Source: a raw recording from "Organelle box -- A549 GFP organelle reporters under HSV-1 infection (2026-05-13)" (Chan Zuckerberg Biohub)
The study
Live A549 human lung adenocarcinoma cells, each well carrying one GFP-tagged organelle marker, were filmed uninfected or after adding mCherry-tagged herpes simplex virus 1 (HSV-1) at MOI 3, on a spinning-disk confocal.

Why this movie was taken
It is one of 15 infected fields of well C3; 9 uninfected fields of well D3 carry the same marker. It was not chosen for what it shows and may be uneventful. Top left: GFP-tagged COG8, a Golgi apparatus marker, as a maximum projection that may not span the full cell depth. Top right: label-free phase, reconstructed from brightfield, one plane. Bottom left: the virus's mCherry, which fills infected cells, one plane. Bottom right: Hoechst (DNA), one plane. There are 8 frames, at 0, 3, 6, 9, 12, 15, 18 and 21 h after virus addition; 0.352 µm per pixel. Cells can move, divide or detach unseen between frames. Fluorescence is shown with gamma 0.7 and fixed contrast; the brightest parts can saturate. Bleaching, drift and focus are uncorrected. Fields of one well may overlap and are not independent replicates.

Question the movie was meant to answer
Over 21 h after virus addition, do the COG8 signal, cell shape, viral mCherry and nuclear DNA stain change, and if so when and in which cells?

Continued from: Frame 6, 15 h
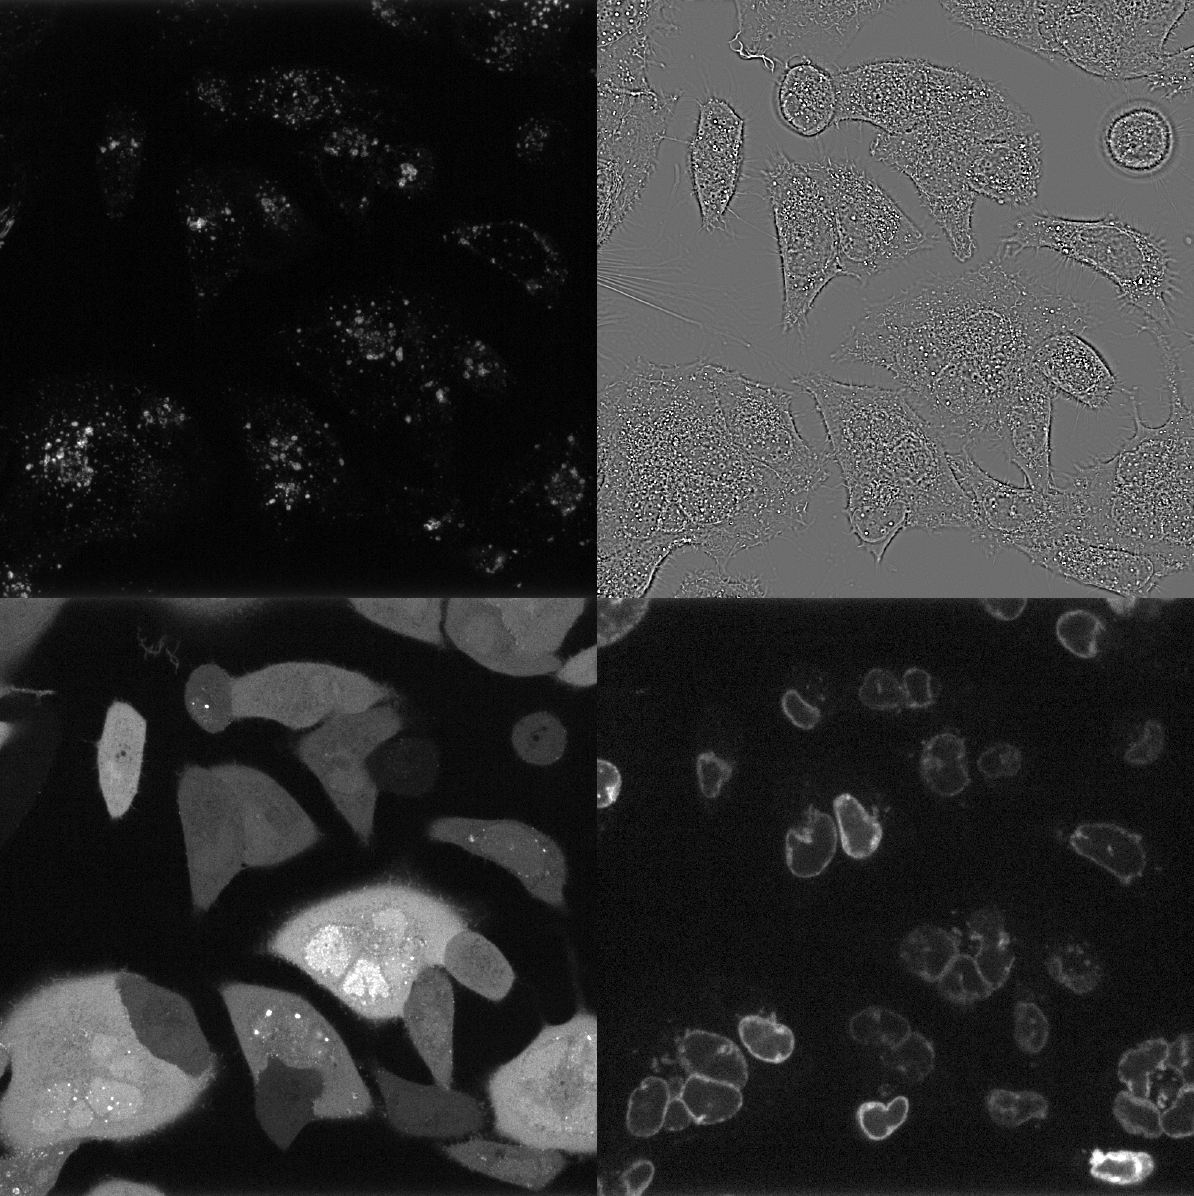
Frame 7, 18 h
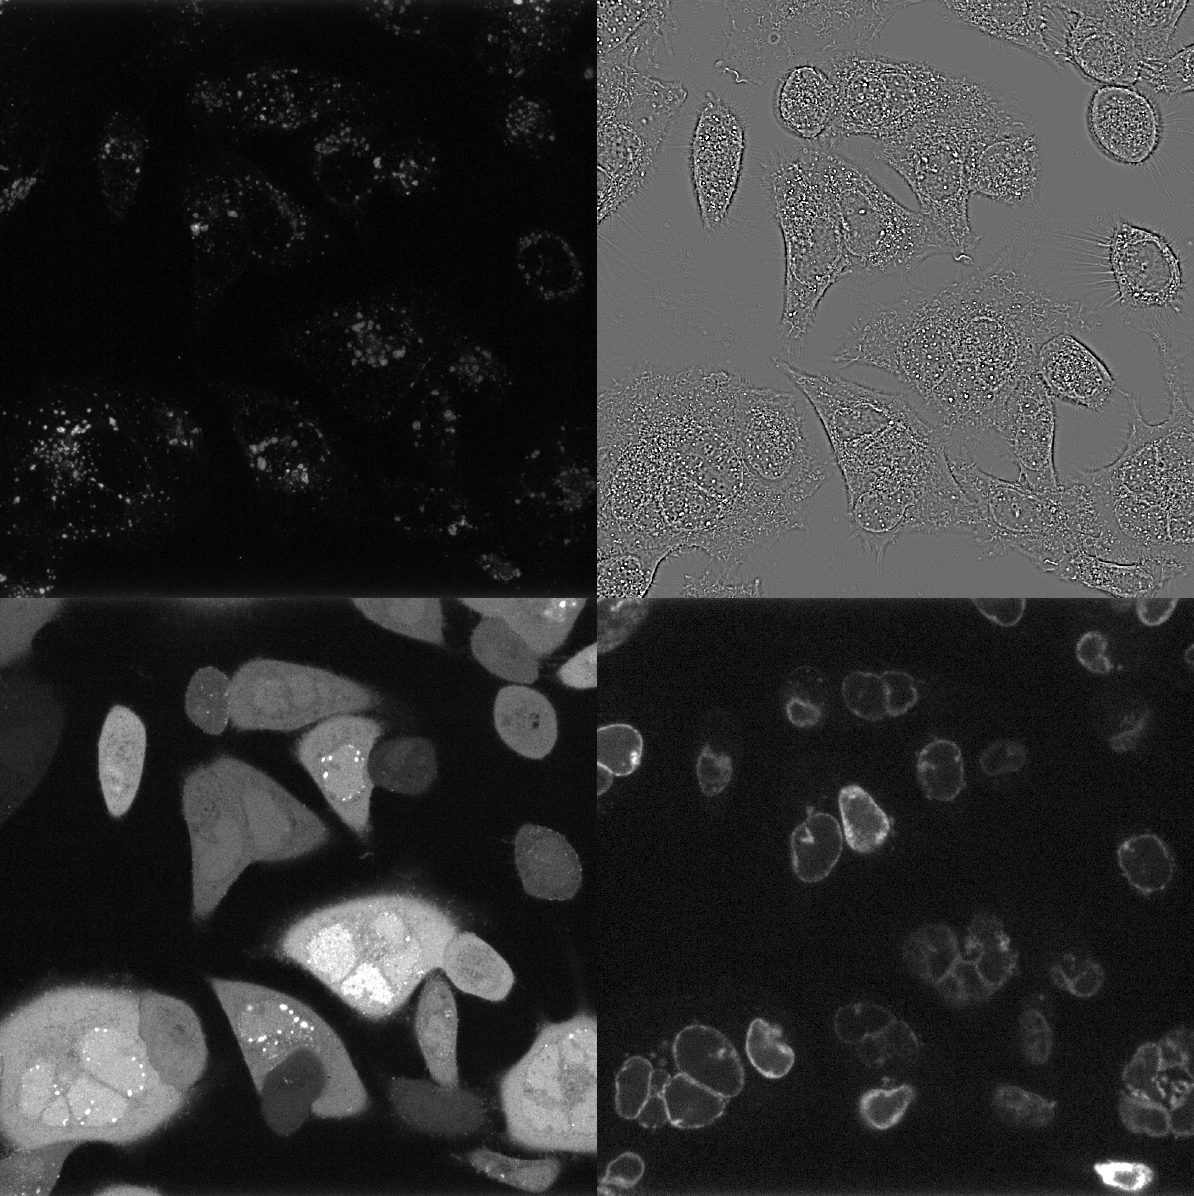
Viral protein now builds up at nuclei as infection matures. The cell below the upper syncytium brightens strongly, and new mCherry puncta ring the rim of its nucleus. More puncta also gather around the paired nuclei of the lower-middle cell and along nuclear borders in the lower-left syncytium. They may be tagged viral protein at nuclear-envelope egress or assembly sites, or simply aggregates. In the central syncytium, mCherry in two nuclei strengthens further.

In the middle pair, the two COG8 clusters have merged into one scattered field of dots, which makes fusion more likely, though not certain. The dim cell against the lower-left syncytium gains mCherry but keeps a distinct edge, so its own viral expression is the likelier source.

The elongated cell at the right has contracted to an oval, leaving retraction fibres, with COG8 dots around a rounded, rim-stained nucleus. The previously round right-edge cell has instead enlarged and brightened, so rounding is not necessarily terminal. Total COG8 signal has fallen to about 30% of its 0 h level with little change in nuclear number, while three uninfected fields keep at least 90% of theirs. Bleaching alone is therefore unlikely; the protein may be lost or spread too thinly to detect, and focus could contribute.

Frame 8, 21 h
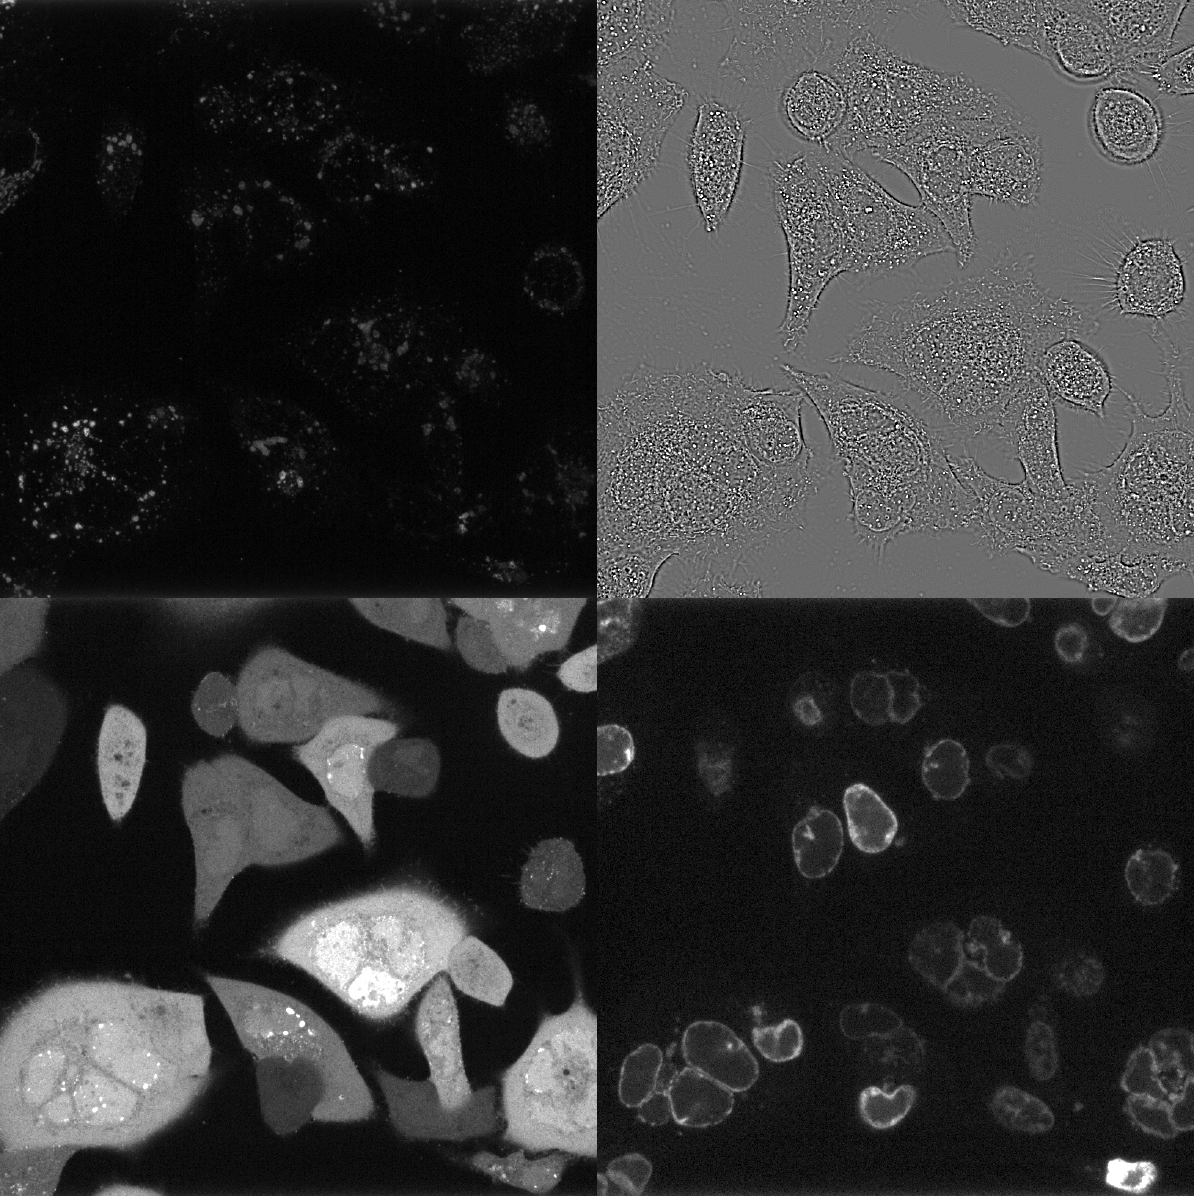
The lower-left syncytium has now fused with the dim cell that had pressed against it since 12 h. The sharp mCherry step between them has vanished and the signal is nearly even out to that cell's far edge, as expected once a membrane opening lets cytoplasm mix. The acquired nucleus keeps its own rim-stained, indented form, and its COG8 dots stay beside it, so nuclei and Golgi remnants mix more slowly than soluble mCherry. Fusion remains selective: the dim cells against the lower-middle cell and below the upper syncytium keep sharp borders.

In the central syncytium, more mCherry puncta outline the nuclei, consistent with continuing assembly or aggregation. The upper spindle-shaped cell now contains several mCherry-excluding bodies, probably vacuoles, and its Hoechst is fainter, suggesting advanced damage, though focus may contribute.

COG8 remains scattered in most cells, with no compact ribbons re-formed. Most cells remain attached, and none visibly lyses.

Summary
The COG complex tethers vesicles that recycle Golgi enzymes. At 0–3 h most A549 cells keep COG8 in a compact ribbon beside the nucleus, and one mitotic pair rebuilds its clusters on returning to interphase. HSV-1 then takes over asynchronously. Viral mCherry is first visible at 6 h in a few cells, reaches about 60% by 9 h and nearly all by 12 h, still at unequal levels.

Fusion seems to start with the first mCherry: at 6 h the lower-right and central positive cells each hold three nuclei, and a lower-middle pair joins by 9 h, probably through viral glycoproteins. The lower-left syncytium visibly gains another cell between 18 and 21 h. Hoechst-stained DNA lines nuclear rims in a few cells at 6 h and many from 9 h, consistent with viral replication compartments displacing chromatin. COG8 ribbons break into rings, fragments and dots, and no compact ribbons return by 21 h. mCherry later concentrates in some nuclei and in puncta, perhaps at assembly sites. Some cells contract, round or re-spread, but most remain attached, with no visible lysis.

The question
Yes, all four readouts change, and three uninfected fields of another well make infection the likely cause. Those fields stay mCherry-dark, keep COG8 ribbons to 21 h, and their nuclei roughly double in number while this field's stay near 30. mCherry appears at 6 h in the spindle-shaped cell, the central and lower-right cells and a few others near the edges. COG8 is already scattered in the spindle-shaped cell at 6 h but still clustered in the two young syncytia; fragmentation is widespread by 12 h and the late-starting middle pair follows by 15 h. Total COG8 signal falls to about a fifth by 21 h but hardly falls in uninfected fields, so bleaching alone is unlikely. Chromatin margination begins by 6 h in the lower-right syncytium and is clear at 12–21 h. Cell cover falls from about 87% to 70% by 9 h, while two measured uninfected fields close to 97%; yet contraction begins in mCherry-dark cells and can reverse, so it marks infected cells poorly. Hoechst dims faster here over 0–6 h, but uninfected nuclei also lose a third or more by 21 h, so late dimming is not specific.

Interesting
1. Fusion is selective. The lower-left syncytium merges with one neighbour after at least 6 h of contact, while the dim cell against the lower-middle cell keeps its border. Fusion may require enough viral glycoprotein or receptor at the contact. I am fairly sure of fusion, unsure of its cause. Test with mixed cells carrying two cytosolic dyes, gB or gD blockade, and strain sequencing for syncytial mutations.

2. Chromatin margination does not scale with mCherry. That same dim cell has a strongly rimmed, indented nucleus at 15 and 21 h. Its infection may be advanced with poor reporter expression, or it may be stressed. Confidence in the mismatch is high, in its cause low. Stain ICP4, ICP8 and lamin, and test a viral polymerase inhibitor.

3. COG8 forms large rings before finer dots, clearest in the central syncytium (9 to 12 h) and slower in the lower-left one (9 to 15 h). Golgi membranes may swell before vesiculating, perhaps under virion traffic; in other work Golgi fragmentation accompanies capsids reaching the cytoplasm (PMC7948757). Confidence is moderate, as the projection can mislead. Test with cis- and trans-Golgi markers, faster 3D imaging and correlative electron microscopy.

